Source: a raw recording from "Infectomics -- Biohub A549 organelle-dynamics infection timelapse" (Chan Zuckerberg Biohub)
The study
Live A549 human lung adenocarcinoma cells carrying fluorescent reporters were imaged over time in 3D on Mantis, a combined label-free and light-sheet microscope. The collection compares uninfected cells (well B2), dengue virus at MOI 5 (B3) and Zika virus at MOI 5 (B4), with 81 fields per condition.

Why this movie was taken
It is one of many fields of the Zika well, not chosen for what it shows, and may be uneventful. Left panel: fluorescence, green = CAAX-mScarlet (plasma membrane), magenta = H2B-IFP (nucleus). Right panel: label-free phase of the same field, one plane. There are 11 frames, 120 min apart, from 5 h to 25 h after infection (taking the archive's 'hours post perturbation' as the first frame); 0.260 µm per pixel. No channel reports which cells are infected. Fluorescence is a projection that may not span the cells' whole depth, shown with gamma 0.7 and fixed contrast; the brightest parts can saturate. Bleaching, drift and focus were not corrected. Fields of one well may overlap, so they are not independent replicates.

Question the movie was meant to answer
What, if anything, changes in the shape, membrane, nuclei, number and phase texture of cells in a Zika-exposed well between 5 and 25 h, and how does this compare with the uninfected and dengue wells?

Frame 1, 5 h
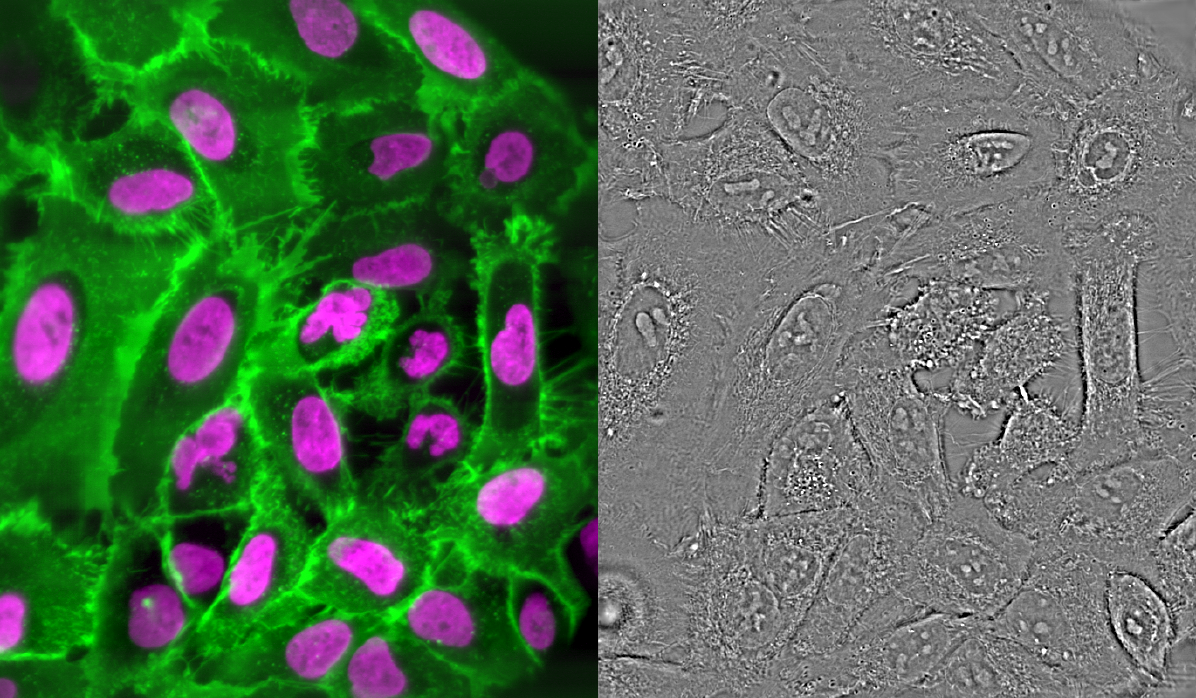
These A549 cells form a flat epithelial sheet, with prenylated CAAX-mScarlet marking the plasma membrane and H2B-IFP marking chromatin. Zika virus is known to enter by endocytosis and copy its RNA on remodelled ER membranes beside the nucleus, usually releasing progeny from roughly half a day onward. The movie asks whether this load on the ER, and the cell's stress and interferon responses, alter cell shape, nuclei or survival.

At 5 h most cells look healthy and in interphase: they are well spread, with smooth oval nuclei, clear nucleoli in phase, and membrane signal concentrated at contacts and in fine protrusions, probably filopodia or retraction fibres.

A central cluster differs. Three neighbouring cells have deeply lobed or curved, compact nuclei, and their cytoplasm is coarsely granular in phase, with ragged borders and gaps beside them. A fourth cell nearby has a lobed nucleus with small chromatin bodies to one side and a granular, droplet-like cytoplasm. Replication compartments can indent nuclei in flavivirus-infected cells, but 5 h is early for that, and nothing here identifies infected cells. Earlier mitotic errors, which this cancer line can make, or stress and early death are equally plausible. Later frames should show whether these cells die and whether the phenotype appears in neighbours.

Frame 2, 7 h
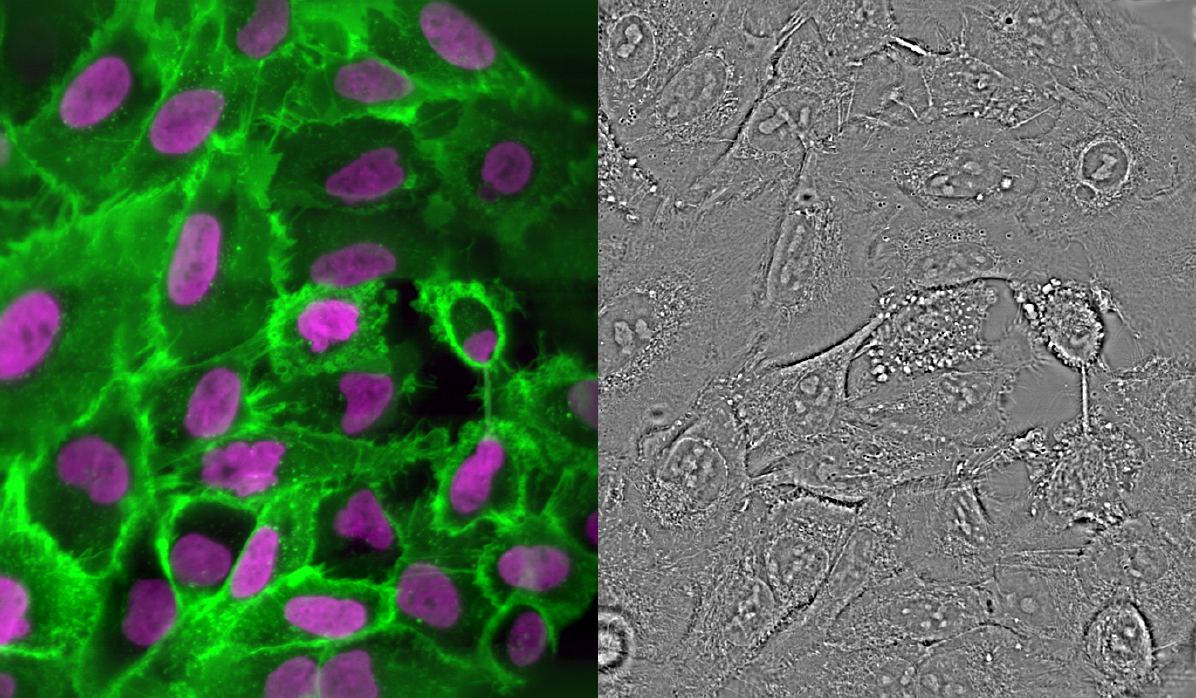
The central cluster is taking divergent paths rather than dying together. The two neighbours with compact, curved nuclei appear to have spread: in their probable successors H2B is more even, the nuclei are larger and smoother though still indented, and phase shows nucleoli in a flatter cytoplasm. This fits sister cells decondensing chromatin after mitosis, which now looks likelier than the early death I raised at 5 h. The division itself was not seen.

Another cell keeps a compact, irregular nucleus while CAAX membrane forms many ring-like profiles around it, probably blebs or vacuoles, above coarsely granular cytoplasm. It is stressed, but its nucleus has not fragmented.

The elongated cell beside the gap has lost its shape. A similarly waisted nucleus, about 150 µm² in area, now lies lower, joined by a thin membrane tether to a rounded body holding an H2B mass a third that size. A fine H2B strand runs inside the tether from one mass to the other, so unequal division with a chromatin bridge is likelier than retraction with fragmentation, although no mitosis was seen. Most other cells still have smooth, oval nuclei, so no spreading cytopathic effect is evident.

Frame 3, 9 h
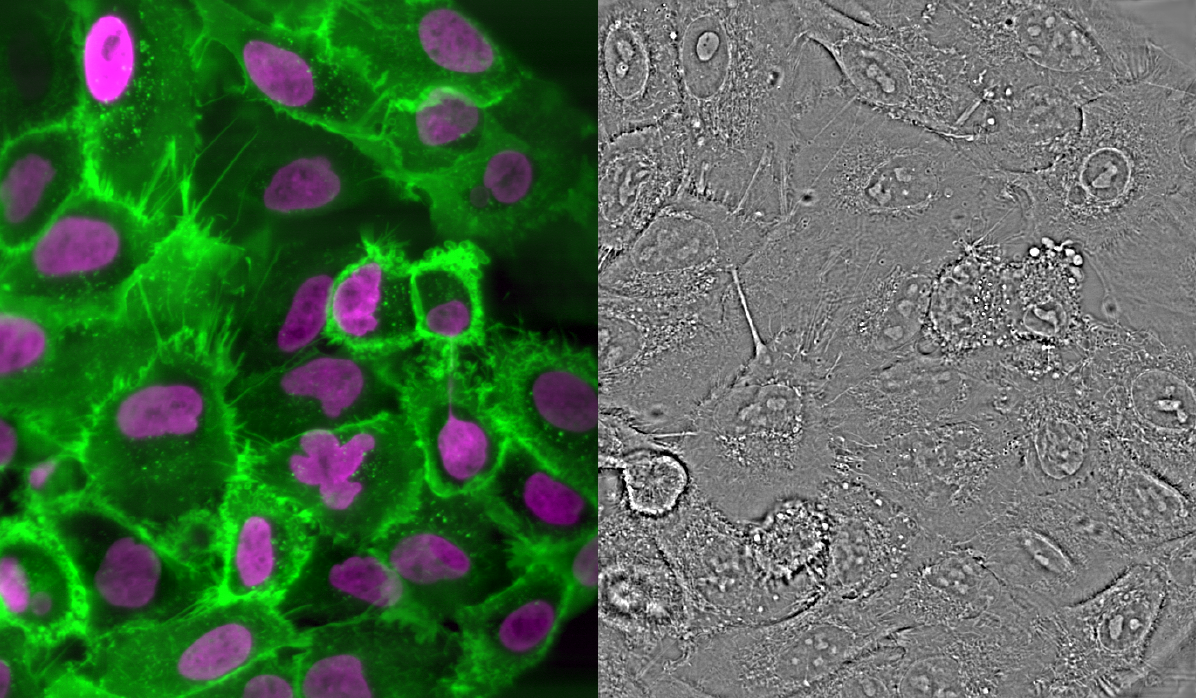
The tethered pair still looks like two daughters of a faulty division. The fine H2B strand persists along the tether, and the lower nucleus is now drawn to a point where the strand begins, while its other end meets the small chromatin mass in the upper body. A chromatin bridge with unequal segregation therefore remains the best reading. In other cells such bridges persist for hours in interphase and pull on nuclei.

The stressed, blebbing cell is probably the one now pressed against that upper body, with a bright, scalloped nucleus at its edge and granular cytoplasm, but no nuclear fragmentation. Below, one cell carries a deeply lobed nucleus in well-spread cytoplasm, more consistent with aberrant nuclear reassembly than with death.

Neighbours have spread into much of the gap, trailing fine fibres. Toward the lower left, one of two neighbouring oval-nucleus cells has rounded into a granular, refractile sphere whose chromatin lies outside the projection, so it may be entering mitosis or dying; another rounded cell lies nearby. Most nuclei remain smooth, and none of this is attributable to Zika specifically.

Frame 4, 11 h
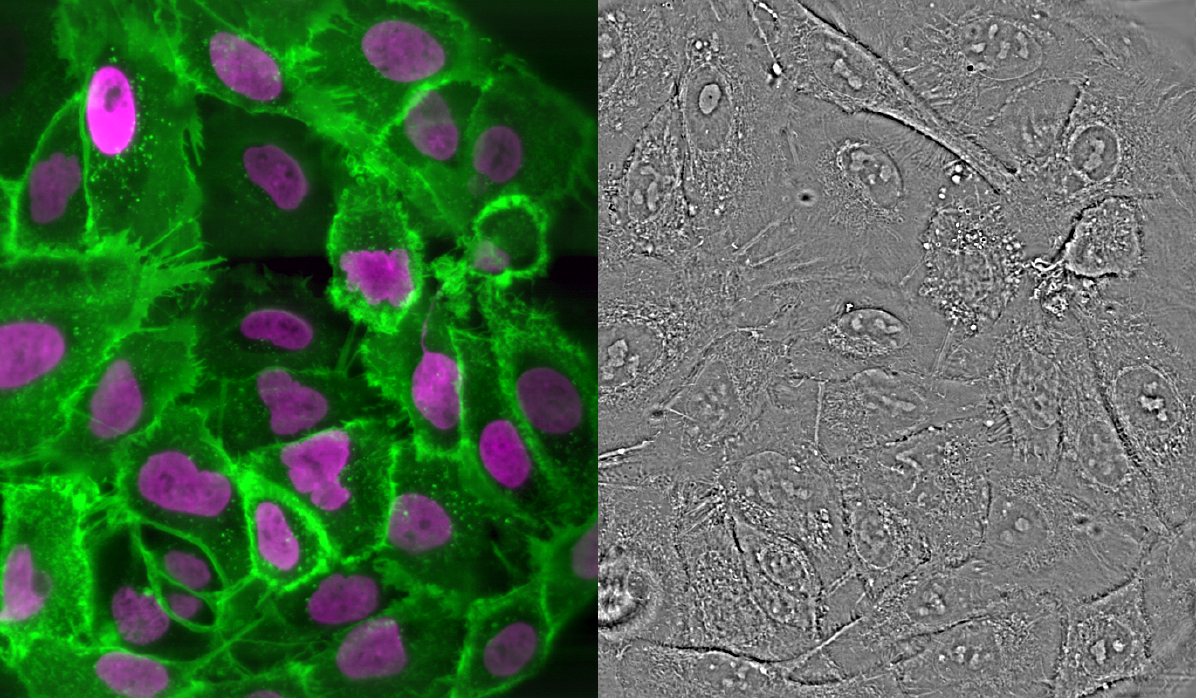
The faulty-division pair is moving apart as cells while staying linked by chromatin. The upper daughter has moved away, is rounded and refractile, and keeps her small H2B mass, with ragged membrane left beside her. From the drawn-out nuclear tip of the larger, spread sister, an unbroken H2B strand curves up past that debris and joins the small mass, so the bridge has bent and slackened rather than broken.

The stressed cell has separated from this pair. Its nucleus, if I follow it correctly, is broader, bright and raggedly lobed, amid persistent blebs and granular cytoplasm. It has not fragmented into apoptotic bodies, so disturbed chromatin or abnormal mitosis remains as possible as slow death.

The deeply lobed nucleus below has drawn its lobes closer together in well-spread cytoplasm, so it looks viable. At the lower left, the granular sphere has given way to two small, closely pressed cells with nuclei of about 80 and 40 µm², most simply newborn daughters, so that rounding was probably mitotic. Beside them, another nucleus has condensed into fine threads, as in prophase. The cell cycle is therefore running, most nuclei remain smooth, and there is no field-wide cytopathic change.

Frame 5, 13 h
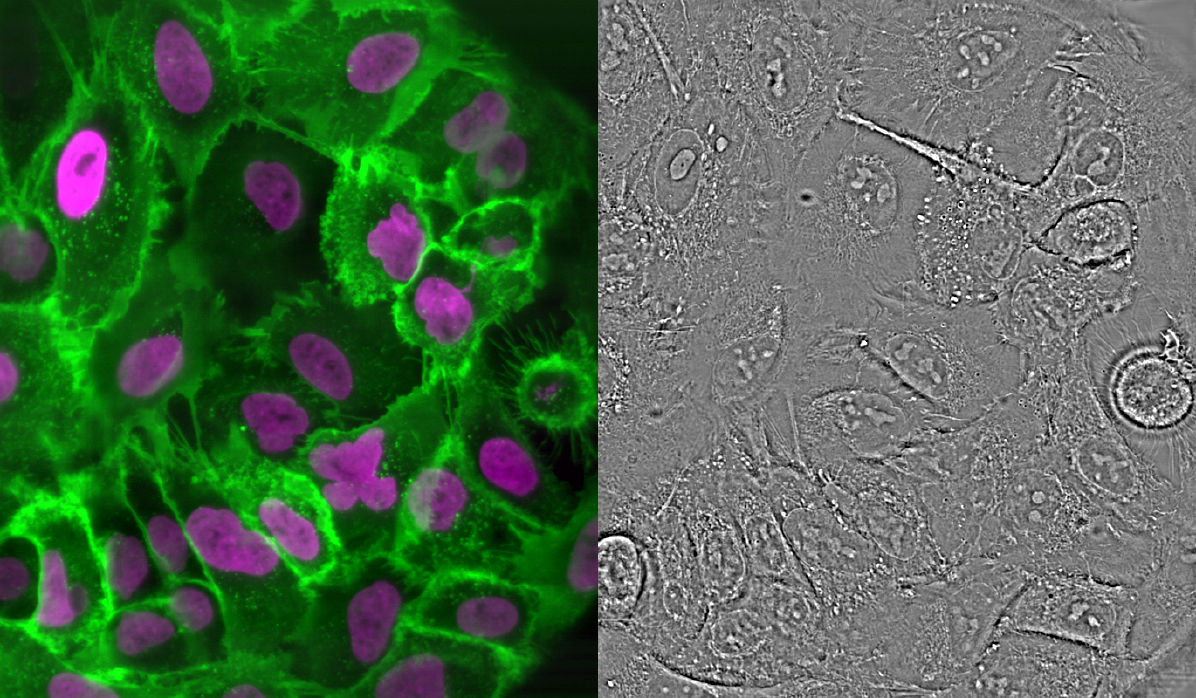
A neighbour at the right edge of the cluster has probably entered mitosis. Where a flat cell with an oval nucleus and clear nucleoli lay at 11 h, there is now a refractile sphere anchored by radiating membrane fibres, with a small, mottled H2B mass inside. Such retraction fibres favour mitotic rounding, but without a resolved metaphase plate, rounding before death remains possible; the raised chromatin may lie partly outside the projection. At the lower left, four small, smooth nuclei now lie where the daughter pair and the prophase nucleus were, so a second division has probably been completed there.

The larger daughter of the faulty division has probably moved up beside her small sister. Her nucleus is now rounded, but an H2B strand still runs from it to the small mass, so the bridge has survived the sisters' approach.

The blebbing cell remains attached and broadly spread, with a more deeply lobed but unfragmented nucleus, which weakens imminent death. The lobed nucleus below has opened into petals, so the closing seen at 11 h was not recovery. Elsewhere, spreading cells cover most of the central gap, and most nuclei remain smooth.

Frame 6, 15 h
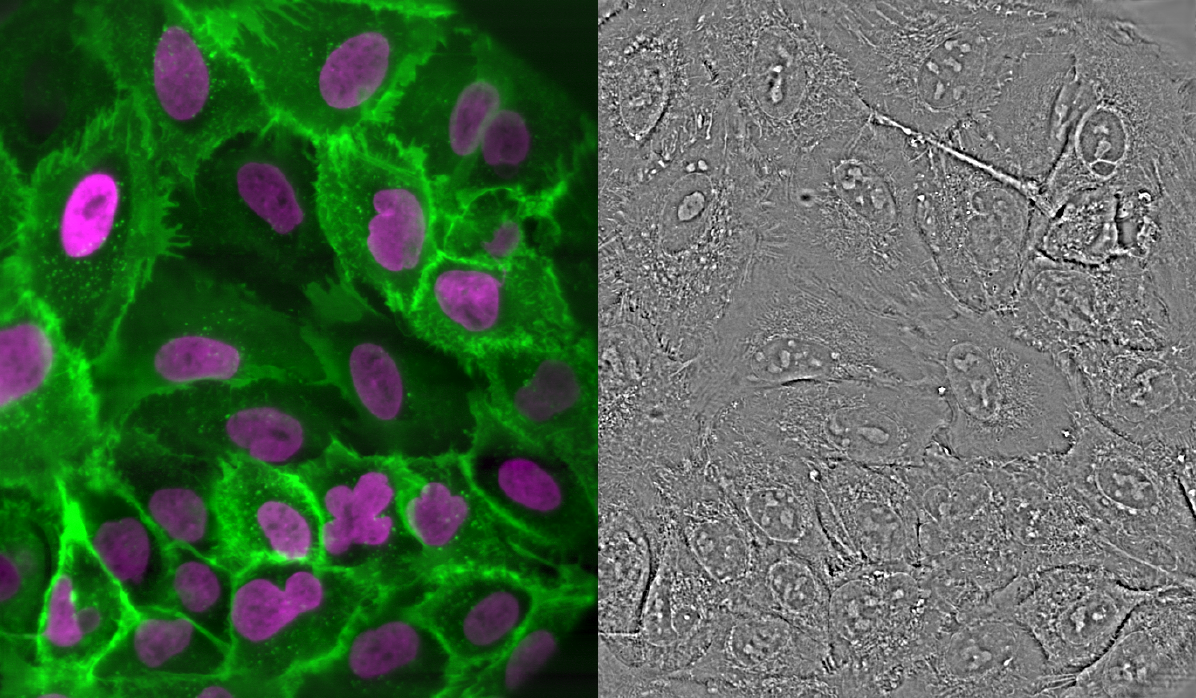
The cell that rounded at 13 h has probably flattened again: at its former position, spread cytoplasm now surrounds one broad, dim nucleus with phase-visible nucleoli. This argues against rounding before death and fits mitotic exit, but no sister is visible. The nucleus carries about half the H2B signal measured before rounding, while a neighbour lost a third, which only weakly favours a division with the sister beyond the field edge. Exit without dividing or replacement by a neighbour is also possible.

The sheet is still spreading. One central cell has released most of the fibres tethering it to cells below, stretched into a thin lamella and elongated its nucleus along that axis, as expected when actin tension reorients.

The formerly blebbing cell now looks recovered, with a smoother, merely indented nucleus and broad adhesion. The larger faulty-division daughter has also spread, still joined by a kinked H2B strand to her small sister, who stays crumpled with little H2B. The petalled nucleus has compacted again, so its lobes fluctuate without fragmenting. Notched or waisted nuclei are also clear in two nearby cells, but Zika cannot be assigned as the cause.

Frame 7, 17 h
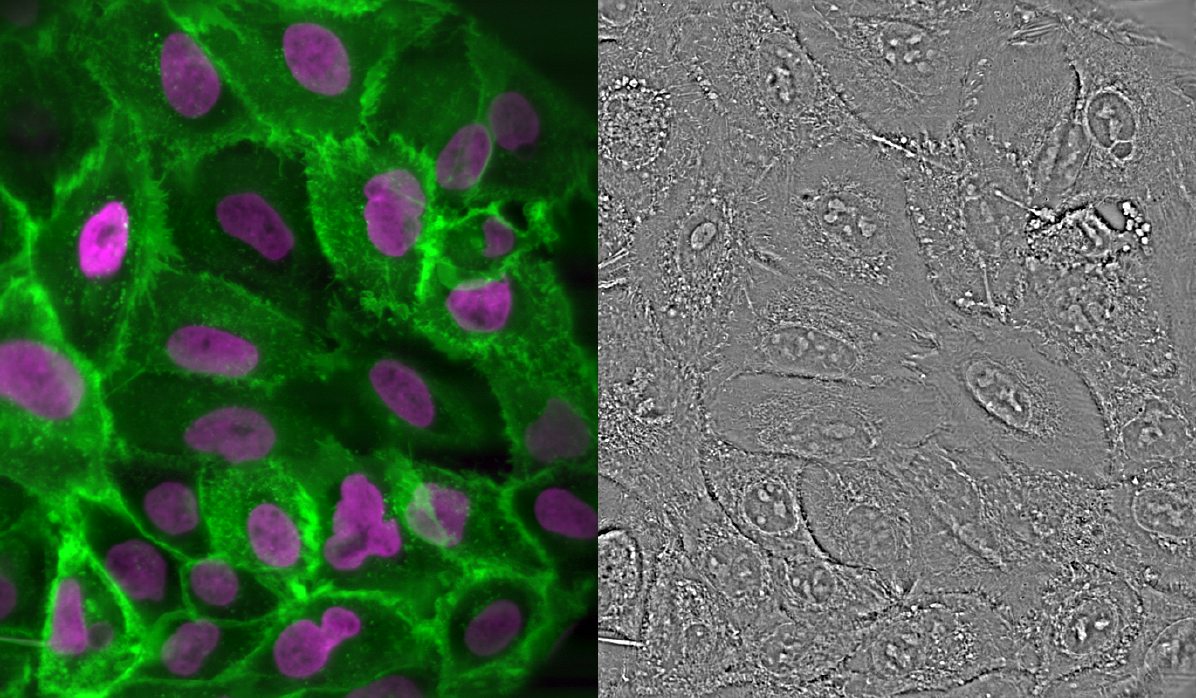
The chromatin bridge of the faulty division has probably broken. A short H2B stub now rises from the larger nucleus and a hooked tip leaves the smaller one, with no strand visible between them. The small daughter's body has become a heap of refractile granules and droplet-like blebs in phase, around an angular H2B mass. Strong contraction, stress or early death could produce this, but her nucleus is no smaller than at 15 h, about 60 µm², and has not fragmented. The larger sister stays spread, although her nucleus is now cut off flat where it meets the small cell's membrane, suggesting mechanical compression or overlap.

Below, the petalled nucleus has stretched into a knobbly column, and a nearby waisted nucleus now has a lobe on a narrow neck. Uneven cytoskeletal pull on a weak or misassembled envelope could do this, and neither has broken up. By contrast, the notched nucleus in the central sheet has smoothed, so that notch was transient.

The central cells are settling: the broad lamella has given way to a defined border with short protrusions. Coarse granules now ring one nucleus at the upper left, a stress or vacuolation candidate, but focus may contribute and infection remains unknown.

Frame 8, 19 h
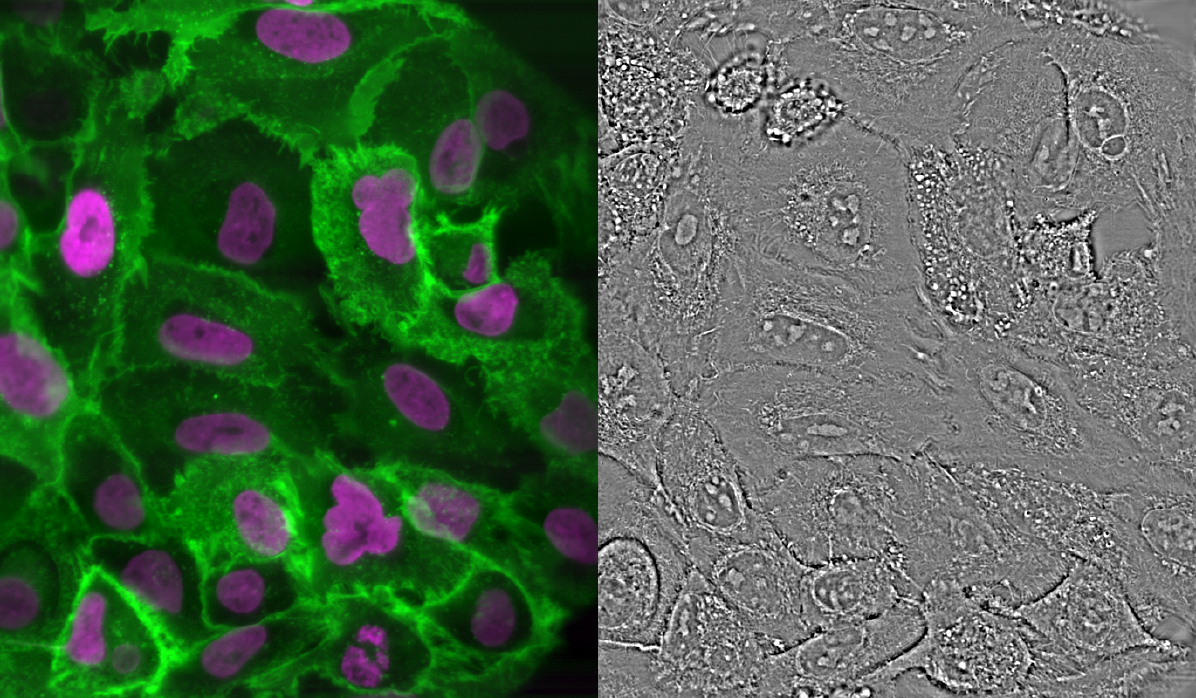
Two cells have probably entered or passed through mitosis, so the cell cycle is still running in this well. At the upper left, a flat cell with an oval nucleus has been replaced by two adjoining refractile spheres, most simply newborn daughters. Their H2B is not visible, perhaps because they sit above the projection, so paired rounding before death is not excluded. Near the bottom, the cell with the necked nucleus probably now holds separate, dense H2B clumps within granular, contracted cytoplasm. This resembles prometaphase with poorly aligned chromosomes, though apoptotic condensation is possible.

The formerly blebbing cell is again coarsely granular, with ring-like membrane profiles and a lobed nucleus, so my 15 h "recovered" was premature; its stress is recurrent. The small faulty-division daughter has drawn into a spiky, adherent shape with fewer droplets. Her nucleus is narrow but intact, and no H2B strand reaches her sister, so she is contracted rather than clearly dying. The petalled nucleus has shortened into a clover, still unfragmented. Most other nuclei remain smooth.

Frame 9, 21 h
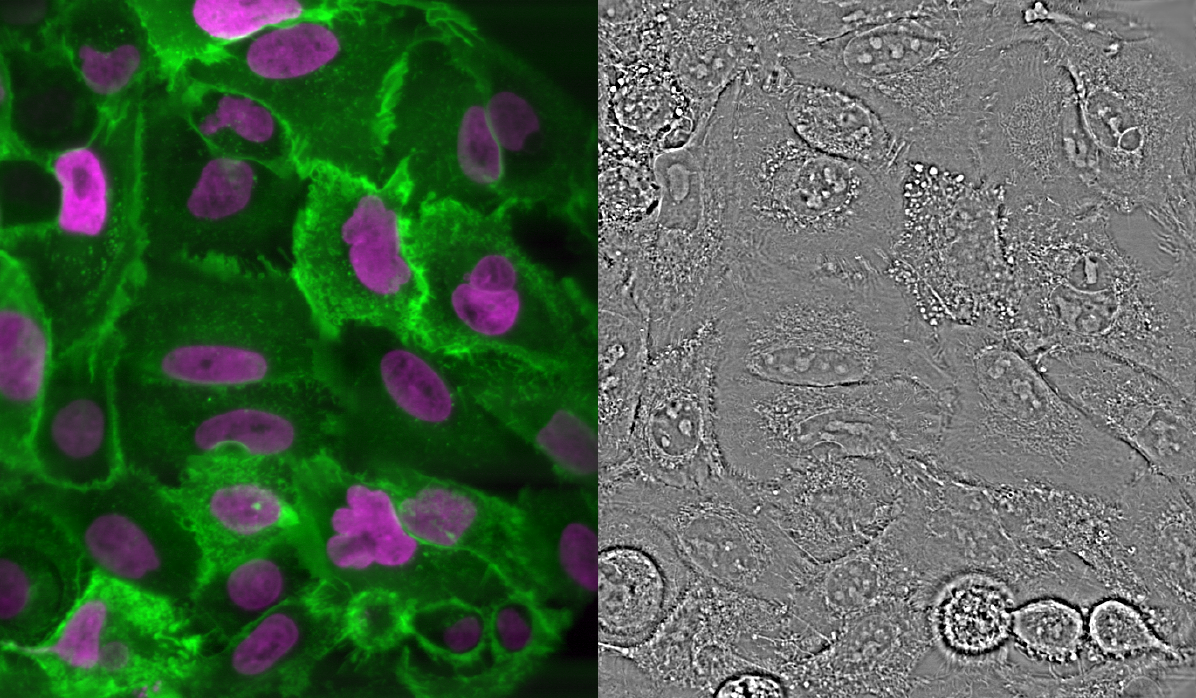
Cells are completing division, so Zika exposure has not stopped the cell cycle here. The paired spheres at the upper left have been replaced by two flat cells with notched, decondensed nuclei, which supports newborn daughters over the death I left open at 19 h. Near the bottom, two small adjoining cells with compact nuclei now lie where one oval-nucleus neighbour was, probably another division. The clumped-H2B cell beside it has probably rounded into a refractile sphere whose chromatin is largely out of the projection, in delayed mitosis or dying; it could instead have produced the pair.

The small faulty-division daughter no longer stands as a separate spiky cell, and she has probably fused back with her sister. Two nuclei now lie side by side in continuous-looking cytoplasm, each with its own outline, and phase shows a clear nucleolus in the smaller one. No CAAX membrane encloses the smaller nucleus, which argues against engulfment, though simple overlap is not excluded.

The blebbing cell keeps its ring-like membrane profiles and coarse droplets yet stays adherent, and the petalled nucleus has reopened. A domed neighbouring membrane dents one central nucleus, probably by compression.

